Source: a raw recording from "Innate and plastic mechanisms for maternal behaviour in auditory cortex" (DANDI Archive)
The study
The authors image calcium in excitatory or inhibitory neurons of the auditory cortex of female mice while playing pure tones, recorded pup distress calls, or calls morphed in tempo. They compare pup-naive virgins with females that have experience of pups, and ask how much of the cortex's sensitivity to pup calls is innate and how experience and oxytocin shape it.

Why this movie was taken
It is one recording of many. NV120 is a C57BL/6 virgin never co-housed with pups, a control for hearing calls under the microscope on three consecutive days; this is day 1. Pure tones in half-octave steps were played, but sound times are not stored. In vivo two-photon imaging, one grey panel: a calcium indicator (type not recorded) in excitatory neurons, brighter as calcium rises with firing. Excerpt of raw frames 513-746 of 1450, 3.9 frames per second (about 0.26 s apart), 0 to 58.62 s. A centred 5-frame running mean (1.3 s) and slight spatial smoothing blur brief events; the fine flickering grain is photon noise. Fixed contrast; no motion or bleaching correction. Scale not recorded; orientation may be rotated or mirrored. The excerpt was not chosen for its content and may be uneventful.

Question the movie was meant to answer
Which excitatory cells, if any, change brightness while tones are played to a pup-naive female, and when?

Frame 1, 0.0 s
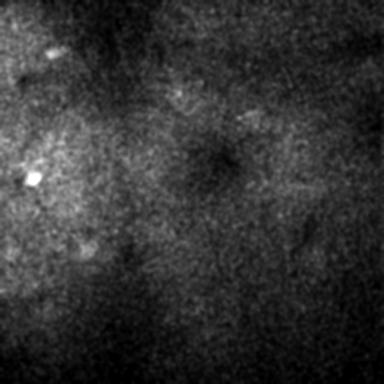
The system is a patch of auditory cortex in a virgin female who has never lived with pups. Its excitatory neurons receive tone-driven input from the auditory thalamus and from one another, while local inhibition, unlabelled here, keeps spiking brief and sparse. When a neuron fires, voltage-gated channels admit calcium, which the indicator binds and brightens; pumps and buffers then clear it over roughly a second. Tones should therefore recruit only cells tuned near the played frequency, and in other work many superficial cortical neurons respond unreliably or not at all.

At this moment most of the population appears to be near resting calcium: few somata stand out from a diffuse haze, probably neuropil, the mesh of dendrites and axons whose pooled signal also includes out-of-focus fluorescence. One compact body is far brighter than everything else, with a dimmer one some distance away and a few faint, soma-sized patches. A single frame cannot say whether the brightest body is firing or simply holds much indicator or chronically high calcium, as overfilled cells do; a rise and decay would decide. The dark swaths and central dim patch are probably shadows of blood vessels, which absorb light and carry no indicator, so silence there is uninformative.

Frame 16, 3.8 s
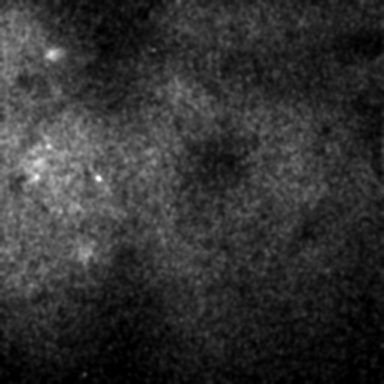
The brightest body loses most of its signal over about 4 s, as calcium clearance would produce after firing that began before the excerpt. Its excess over the surrounding haze falls by roughly a third by 2.3 s and by nearly two thirds by 3.8 s. It fades steadily while a diffuse patch just above it keeps its own brightness, so the change from a compact body to a smaller spot below that patch is what remains as one bright cell dims beside a dimmer neighbour. The upper bright body and the lower soma-sized patch persist as well, which also favours pumps lowering calcium in this cell over a general loss of focus, although faint patches near the central shadow weaken too, so a small axial shift of the brain is not excluded.

A point much smaller than a soma emerges nearby, faint at 3.1 s and bright by 3.8 s. It may be a dendrite or axon segment admitting calcium, or a process brought into focus. No other soma brightens clearly, so no tone-recruited group is evident.

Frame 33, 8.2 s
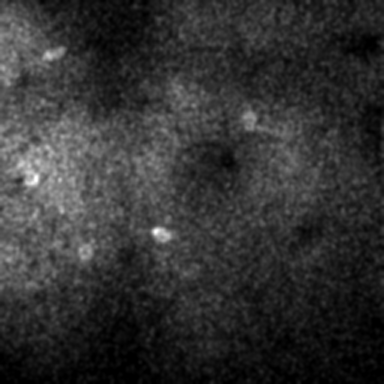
Several excitatory neurons now brighten together, the first plausible sign of group recruitment. Starting at about 7.9 s, within one frame of each other, one soma lights up below the central vessel shadow, a dimmer one appears above it beside a faint process, and a small ring brightens at the left. Rapid onset in scattered cells fits shared excitatory drive, perhaps a tone, opening calcium channels as they fire. The tissue also shifts slightly in the plane over the same second, by less than a tenth of a soma's width, and the upper bright body elongates, so movement may alter focus. A several-fold rise in the soma below the shadow is hard to explain that way, and a decay in place would favour firing.

Before this, the tiny bright point faded by 5.4 s. Just above the left-hand ring, a neighbouring soma became ring-shaped by 6.1–6.7 s, then weakened. Such rings probably show indicator in cytoplasm around a nucleus that excludes it. The lower ringed soma stays visible throughout without a clear transient.

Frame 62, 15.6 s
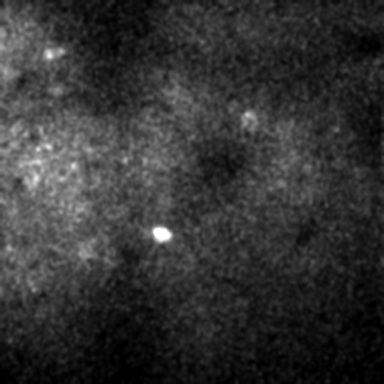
The soma below the central vessel shadow is probably firing in repeated bouts. It holds a peak from about 9 to 10.5 s, dims by 11.8 s, partly recovers at 13.1 s, dims again and peaks once more near 15.4 s, all without leaving its place. Calcium entering with spikes and then being pumped out fits this better than focal drift, because neither the neighbouring ringed soma nor the upper bright body follows all three bouts. This weakens the movement explanation I raised at 8.2 s, at least for this cell.

The soma above the shadow acts as a partial partner. It rises with the first bout, fades by about 10.8 s, sits out the second, and climbs again as a ring from 14.6 s in the same frames as the lower soma's third bout, which points to shared input more than refocusing. The left-hand ringed soma is raised from 8 to 11 s, flashes strongly at 12–13.3 s with the second bout and is quiet at 15.6 s. Beside it, a point smaller than a soma is intense from about 8.7 to 10.8 s, probably a process admitting calcium. The upper bright body swells to a modest peak at 13.8 s, together with a small compact body just below it.

The neurons are therefore only partly synchronous. Different tuning, unreliable responses or spontaneous firing could explain this; without sound times, tone drive remains a guess.

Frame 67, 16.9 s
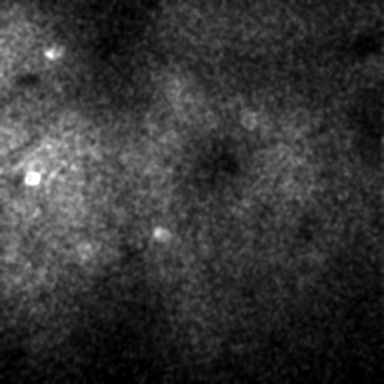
The two most active neurons now swap: the left-hand ringed soma fires while the one below the central vessel shadow recovers. The lower soma dims steadily from 15.6 to 16.9 s, leaving a weak body with one brighter edge, as expected if its firing has stopped or slowed and pumps are clearing calcium. The left soma is barely above the haze until 15.9 s, shows as a ring at 16.1 s and keeps brightening to 16.9 s; the averaging makes its true onset uncertain by about half a second. Opposite changes in these two cells argue against a common drive at this moment and could reflect different tuning or independent spontaneous firing.

A fainter ring directly above the active soma belongs to its dimmer neighbour.

The ring above the shadow weakens over the same second as the soma below it, as it did after their shared rise, so the pair probably ends its bout together. A dark spot, probably a vessel, sharpens below the upper bright body, so slight focal drift may contribute. That bright body itself stays nearly steady, so drift alone cannot easily explain the strong left-hand rise.

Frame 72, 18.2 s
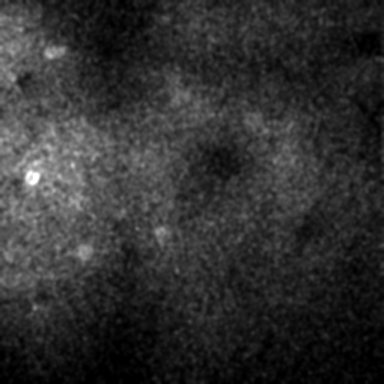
The left-hand neuron has passed its calcium peak but has not returned to rest. Its soma is brightest at 16.9–17.2 s, dims through 17.9 s, then shows a crisp bright ring at 18.2 s. Pumps clearing calcium after a burst would explain the dimming, and the exposed dark centre is probably the nucleus. The slight recovery at the end could be a few more spikes or a better-centred focal plane.

The soma below the central vessel shadow keeps fading without a new bout and is now only a faint patch, consistent with about 2.5 s of little firing since 15.6 s.

Focus probably shifts as well. The upper bright body loses its bright point and spreads into an even, elongated shape, the ring above the shadow dissolves, and fine processes beside the left soma disappear, while the lower ringed soma becomes slightly clearer. The upper body is therefore a less steady reference than I took it to be at 16.9 s. No new group of neurons is recruited.

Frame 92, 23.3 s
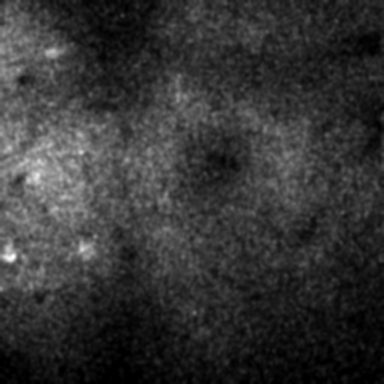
The left-hand neuron fires a second, stronger bout and then returns nearly to rest, so the slight recovery at 18.2 s was probably the start of renewed spiking. Its ring fills in by 18.9 s, as intense cytoplasmic signal swamps the darker nucleus, and it stays bright at 20.0 s. It then fades in place, showing a weak ring at 22.5 s and almost nothing by 23.3 s. A decline this long suggests spiking that tapered off rather than one abrupt stop.

As it quiets, another soma at the left edge, level with the lower ringed cell, rises from a faint patch at 21.5 s to a bright body at 23.3 s. The lower ringed soma brightens modestly too, while its ring sharpens and blurs, so focus may contribute. A small body near the upper edge appears around 20.0–21.5 s and fades.

The soma below the central vessel shadow merges with the haze by 21.5 s. This handover fits sequential recruitment by different tones, or independent spontaneous firing.

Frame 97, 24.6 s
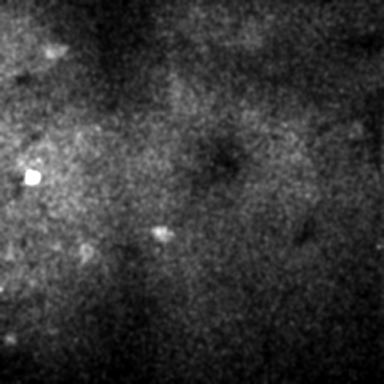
The left-hand neuron and the soma below the central vessel shadow fire almost together, within a wider recruitment that is the clearest coordinated bout since 13.1 s. The left soma is only a weak patch at 23.6 s, shows a bright rim at 23.8 s and is solidly saturated from 24.1 s, so its true peak is hidden. The lower soma emerges at 23.6–23.8 s and climbs through 24.6 s. A third cell near the lower left corner, invisible until about 23.3 s, grows into a compact body over the same interval, and a small body at the far right rises more faintly from about 23.3 s. Given the 1.3 s averaging, their order is uncertain. Steep rises in separated cells fit a shared excitatory input opening calcium channels through spiking, plausibly a tone, though a spontaneous population event would look the same.

Meanwhile the left-edge soma fades from bright to nearly haze by 24.3 s, as pumping after a brief burst would produce, and the lower ringed soma returns to a clearer ring. Focus may contribute to the faintest of these changes, but hardly to the surge of the left soma, which was therefore pausing between bouts at 23.3 s.

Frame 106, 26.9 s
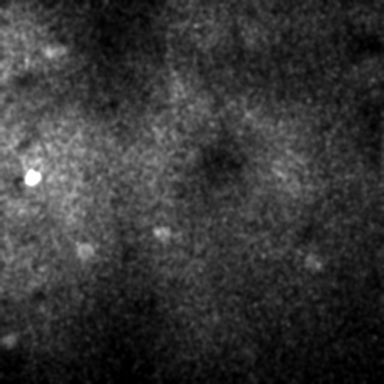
The two neurons that rose together now part ways. The soma below the central vessel shadow peaks by about 25.1 s, then dims in place to a weak body by 26.9 s, as expected if its spiking has slowed and pumps are lowering calcium. The left-hand neuron stays saturated throughout, nearly 3 s in all, which suggests continued firing, though clipping could hide a slow decline from a very high peak. The lower-left cell recruited with them also holds a plateau to about 26.5 s, showing a ring and, near its end, a short process, so it is probably another neuron. A shared input may have started all three bouts, but the cells' own responses or later inputs probably set how long each lasted.

The soma above the shadow rises modestly to a peak at about 25.9 s and fades again, trailing its usual partner below by nearly 1 s; weak, later spiking would explain this, though slight drift remains possible for so dim a cell.

Another soma, at the lower right, emerges by 26.6 s and is clearer at 26.9 s, so a new cell may be joining as the central one quiets. The lower ringed soma fills into an even disc from 25.6 s. That could be a modest calcium rise, or the focal plane moving off its nucleus.

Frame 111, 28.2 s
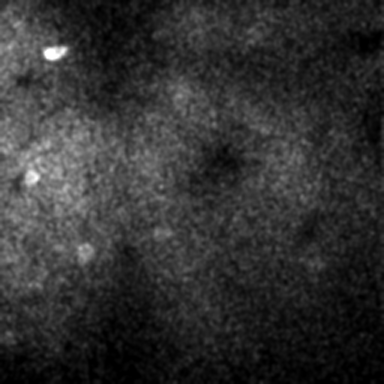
The upper bright body becomes strongly active as the left-hand neuron winds down, another handover rather than a shared bout. The upper body climbs from a modest patch at 26.9 s to saturation in its rounded part by 27.6 s, with a dimmer tapered side brightening too, and stays there through 28.2 s. Such a rise in place fits calcium entering during sustained spiking. A dark spot below, probably a vessel, sharpens around 27.4–27.9 s, so a focal shift may add to it. This body is therefore no longer the steady reference I used at 16.9 s.

The left neuron shrinks from saturation after about 27.1 s to a ring by 27.9–28.2 s, as pumps clear calcium once firing slows. The soma below the vessel shadow keeps fading, and the lower-right soma, clear until about 27.6 s, nearly vanishes by 28.2 s, so its activity was brief. The lower ringed soma persists, its ring returning. Different tuning or spontaneous firing could explain the staggered timing.

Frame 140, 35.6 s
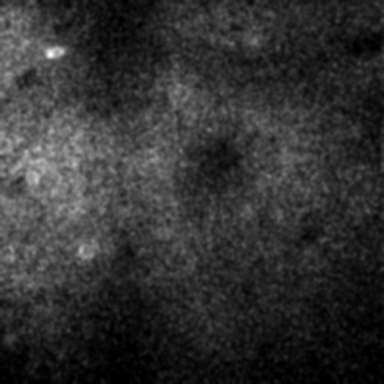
The upper bright body fires a second bout while the other active neurons fall back toward rest. Its signal dips from about 28.4 s to a plateau near 30 s, then climbs again from about 31 s to a second saturated peak near 32.3 s, close to the first, before falling smoothly to a bright point beside a dimmer lobe by 35.6 s. A dip and full recovery in place fit renewed spiking and calcium entry followed by pumping, rather than one slow loss. The small compact body just below it rises faintly at 31.2–32.3 s, so the two may share input, or a slight focal change may touch both.

The left-hand neuron thins from a ring at 29.4 s to haze by 30.7 s, as pumps finish clearing calcium from its long bout. The soma below the central vessel shadow also merges into the haze. The left neuron then shows only a small return from about 33.5 to 34.8 s. A few spikes could explain this, but the probable vessel below the upper body widens at the same time, so refocusing is equally plausible.

The lower ringed soma persists without a clear transient. No wider group is recruited, so if tones continued here they drove few cells in this plane; a gap in the stimuli cannot be excluded.

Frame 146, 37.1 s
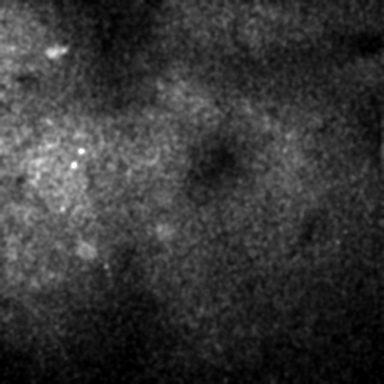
Fine processes, rather than a new group of somata, now become the brightest calcium signals in the left-hand tissue. One point much smaller than a soma is faint from 36.1 s and brightens sharply at 36.9 s, when a second appears close by; both are stronger at 37.1 s, with a weaker third farther below. They are probably dendrites or axons cut in cross-section. The near-joint rise of the first two could mean that they belong to one neuron, with spikes or local synaptic input opening calcium channels along it, or that they share an input.

The soma below the central vessel shadow re-emerges modestly over 36.1–37.1 s, possibly starting another bout, while the left-hand soma shows no clear flash.

Focus is also shifting: the upper bright body flattens, the probable vessel beneath it narrows and the lower ringed soma fills in. Refocusing could therefore reveal these processes, and a decay in place would favour activity.

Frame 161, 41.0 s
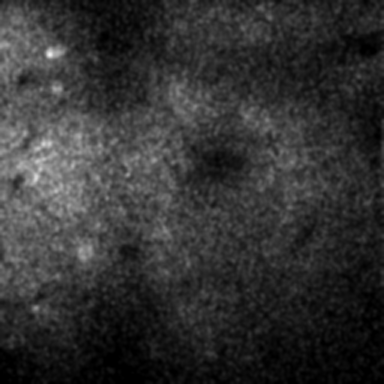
The paired fine processes complete a brief bright episode, while the large somata stay mostly quiet. Both points are strongest from about 37.4 to 37.9 s and then fade in place, one nearly gone by 38.7 s and the other about 0.4 s later; the weaker third point is gone by 38.4 s. Decay within a second fits channel opening followed by pumping, in branches of one neuron or in separate processes with common input, and the unequal ends favour partly separate processes. Movement remains a serious alternative: the tissue slides sideways by about a tenth of a soma's width from 36 to 38 s and slips back just as the points fade, and such thin structures vanish with small axial shifts that somata tolerate (PMC7318612).

The soma below the central vessel shadow sinks back by 38.4 s, so its return was small, and the left-hand neuron does not fire visibly.

Around 40.4 s, small bodies appear below the upper bright body, at the lower left and briefly at the upper edge. The one below the upper body rises and loses almost half its signal within about 1.5 s, as a weakly active cell would, while the upper body brightens slightly with it. A dark spot, probably a vessel, also sharpens beside the lower ringed soma, so focal drift may help reveal them. Tone-driven recruitment is not established.

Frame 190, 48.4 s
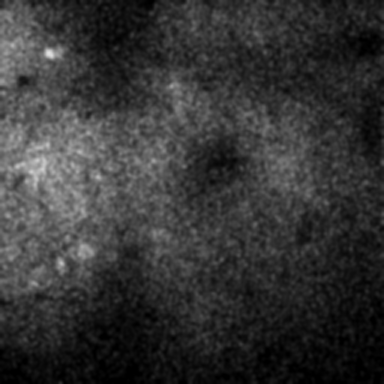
The local excitatory population stays mostly near rest for these 7 s, with one small bout shared weakly by two cells. The soma below the central vessel shadow strengthens from about 41.2 s, is clearest from 42.2 to 44.3 s and then sinks almost into the haze by 48.4 s. The soma above the shadow brightens faintly over the same start, from about 41 to 43.3 s, as it has in this partner's earlier bouts. A few spikes in each, followed by calcium clearance, would explain this, since the nearby lower ringed soma stays visible throughout. The left-hand neuron does not flash, so the shared input, if any, did not reach it strongly.

A lone point far smaller than a soma, between the left-hand cells and the central shadow, appears at about 41.5 s, is intense through 42.8 s and is nearly gone by 43.8 s. It is probably calcium briefly entering a dendrite or axon segment; a point at the same place flashes in another recording of this mouse, which argues against a passing particle.

The small body below the upper bright body fades into the haze by about 42 s. At 48.4 s another appears beside the lower ringed soma; whether it is firing or refocused is open. If tones were playing, most of these neurons did not visibly respond.

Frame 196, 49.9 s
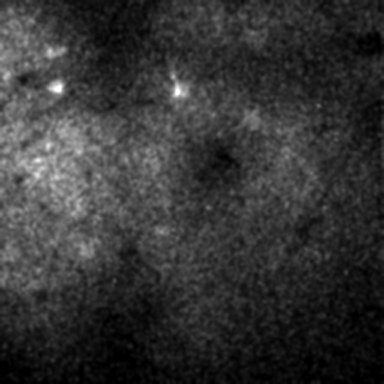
Two separated cells now brighten almost together, the clearest candidate for group recruitment since 24.6 s. A compact body below the upper bright body is barely visible at 49.1 s and intense by 49.9 s. A soma-like body with a short upward process, between the central vessel shadow and the upper edge, grows from a faint patch over the same interval. Both leave baseline in the same frame, at about 49.2 s. The 1.3 s averaging would turn even an abrupt calcium rise into a ramp of this length. Shared excitatory drive, perhaps a tone, could explain the pairing, with the process probably a dendrite filling with calcium.

The soma above the shadow joins weakly from 49.2 to 49.7 s, while its usual partner below barely changes, so this group differs from the earlier ones. The left-hand neuron does not flash, and the small body beside the lower ringed soma fades by about 49.4 s.

The upper bright body changes form and a dark line, probably a vessel, appears between the two bright cells, so refocusing may contribute. Decay in place would favour firing. The compact body lies where one appeared at 13.8 and 40.4 s, so it is probably a recurring cell.

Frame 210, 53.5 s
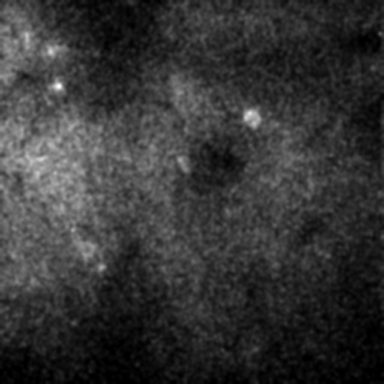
The pair that brightened together at 49.9 s also dims together, and the soma above the central vessel shadow then takes over. Both cells hold through 50.4 s and drop sharply by 51.2 s, as calcium clearance after a brief shared bout would produce. The compact body dims in place and partly recovers by 52.7 s as a smaller, intense point, so it meets my decay test better. The cell with the upward process instead breaks into small points and then a diffuse patch, so leaving focus may add to its loss.

The soma above the shadow climbs from 51.2 s into a bright, round body with a ring-like edge by 53.0–53.5 s, its strongest bout so far. Such a localized rise suggests calcium entering during a burst. The soma below the shadow falls over the same seconds, so the two do not always share their drive; this bout could follow another tone or be spontaneous.

The tissue shifts abruptly by about an eighth of a soma's width near 52–52.5 s. The soma was already rising by then, so movement cannot have started its bout, but it may have sharpened it and may reveal the small body that appears at the vessel shadow's rim and a point beside the lower ringed soma. The left-hand neuron stays quiet.

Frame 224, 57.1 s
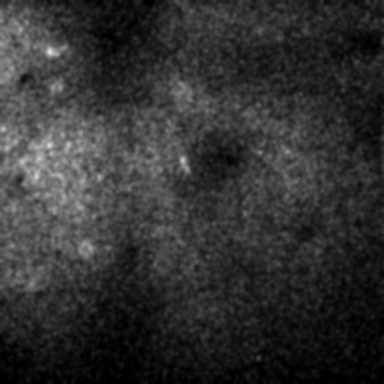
The soma above the central vessel shadow finishes a short bout and returns to rest. It dims in place from 53.5 s, is a faint ring by 54.8–55.3 s and is lost in the haze by 56.6 s. A decline over 2–3 s fits calcium being pumped out after spiking, and the tissue keeps its new position meanwhile, so the fade is not a return to the old focal plane. The compact body below the upper bright body also falls away by 54.8 s, then begins a modest return as a faint, ring-like patch at 57.1 s.

The small body at the vessel rim brightens to 54.0 s, dips near 55 s, peaks again at about 56.3 s and is weakening by 57.1 s. A full soma sits at this place in another recording of this mouse, so the narrow sliver is probably the edge of a cell grazed by the shifted plane, and its two peaks suggest that this cell also fires.

Fine points in the left-hand tissue emerge from 54.0 s, are clearest at 55.3–55.8 s and weaken by 57.1 s, perhaps local calcium entry into dendrites or axons.

Focus probably still varies: the upper bright body becomes a curved edge, the probable vessel below it darkens and the lower soma regains its ring. Tone drive remains unproven.

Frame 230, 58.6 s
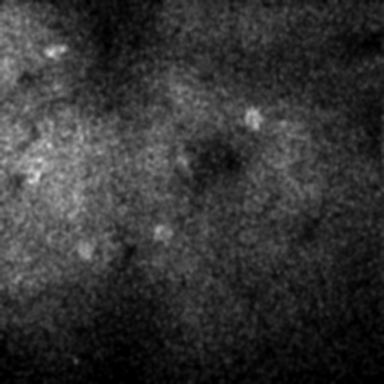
Two separated excitatory neurons brighten together as the excerpt ends, another candidate for shared drive. They are the somata above and below the central vessel shadow, the pair that rose together at 8 and 14.6 s. Neither stands out at 58.1 s; both are faint at 58.4 s and clear, soma-sized bodies by 58.6 s. Because the averaging spreads onsets, the underlying calcium entry could be an abrupt response to one input, perhaps a tone. The upper cell also fired alone at 53 s, so it can be driven without its partner.

The left-hand tissue shows a modest, broken ring from about 58.1 s, perhaps weak somatic activity. Meanwhile the sliver at the vessel rim fades, and the small patch below the upper bright body peaks at about 57.6 s and then sinks toward the haze, a small bout of its own. The lower ringed soma fills in around 58.1 s, so focus may vary a little, though the tissue makes no abrupt shift here and the paired rise is steeper than these changes. The movie ends before a decay can confirm firing, and without sound times tone drive stays unproven.

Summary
This patch of auditory cortex works through sparse firing. Spikes open calcium channels in a few excitatory neurons, and pumps then clear the calcium over seconds, while most of the tissue stays a haze of neuropil. The left-hand neuron is ending a bout at 0–4 s, fires at 8–11, 12–13, 16–20 and 24–27 s, and is then largely quiet apart from a small return near 34 s. The soma below the central vessel shadow is active around 8–16 s in three bouts, at 24–26 s, and weakly at 41–44 s. The soma above the shadow rises with it at 8 and 14.6 s, more weakly around 26 and 42 s, peaks alone at 53.5 s, and both are rising at 58.6 s. The upper bright body surges twice, near 28 and 32 s. A compact body and a cell with an upward process brighten together at 49.2–50 s. Fine processes flash at 37–38 s. The tissue shifts slightly near 7–8 s, 36–38 s and 52 s, so the thinnest and dimmest signals are the least secure.

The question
The movie answers this partly: it shows which cells change and when, but not whether tones caused it. The left-hand neuron, the soma below the shadow and the upper bright body change most convincingly, several-fold and in place. The soma above the shadow and the compact body are dimmer but recur. Joint onsets come at 7.9 s (three cells), 14.6 s (two), 23.6–23.8 s (at least three, including one at the lower left), 49.2 s (two, with a third weakly) and 58.4 s (two). The lower ringed soma shows no transient beyond the fluctuation of nearby haze. In other work about 25–35% of neurons in a field respond to half-octave tones in C57BL/6 and hybrid mice (PMC7331716), so a few responders would be expected. Without sound times, spontaneous firing fits equally well, and one session cannot reveal any effect of pup experience.

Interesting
1. The somata above and below the central shadow are the most consistent partners. Their rises coincide more closely than in any time-shifted comparison of the same traces, whichever joint bout is left out, and they tend to coincide in this mouse's pup-call recording too. Yet the upper one fires alone at 53 s, and the left-hand neuron joins at 8 and 24 s but not at 14.6 s. They may share input or be weakly connected, or share tuning. My confidence is moderate for the coupling and low for its cause. Sound-aligned unsmoothed traces with silent blocks would test this.

2. The left-hand neuron's strong bouts are confined to the first half. Adaptation to repeated tones, a change in arousal, a changed tone order or loss of focus could explain the later quiet. It also stays dim through the whole excerpt of the pup-call recording of the same field, so a quiet minute is not unusual for it. My confidence in the quieting is moderate, because axial drift is uncorrected. Axial tracking with a structural label, randomized tones and pupil recording would separate these.

3. Paired fine processes appear together at 37 s and end about 0.4 s apart, without a flash in the left-hand soma. They could be branches of one out-of-plane neuron or separate axons with common input; in the pup-call recording only one of them flashes, which favours separate processes. The tissue slides sideways during the same 2 s, so my confidence that this was a calcium transient is only low to moderate. Sparse labelling and fast volumetric imaging could trace them to their somata.

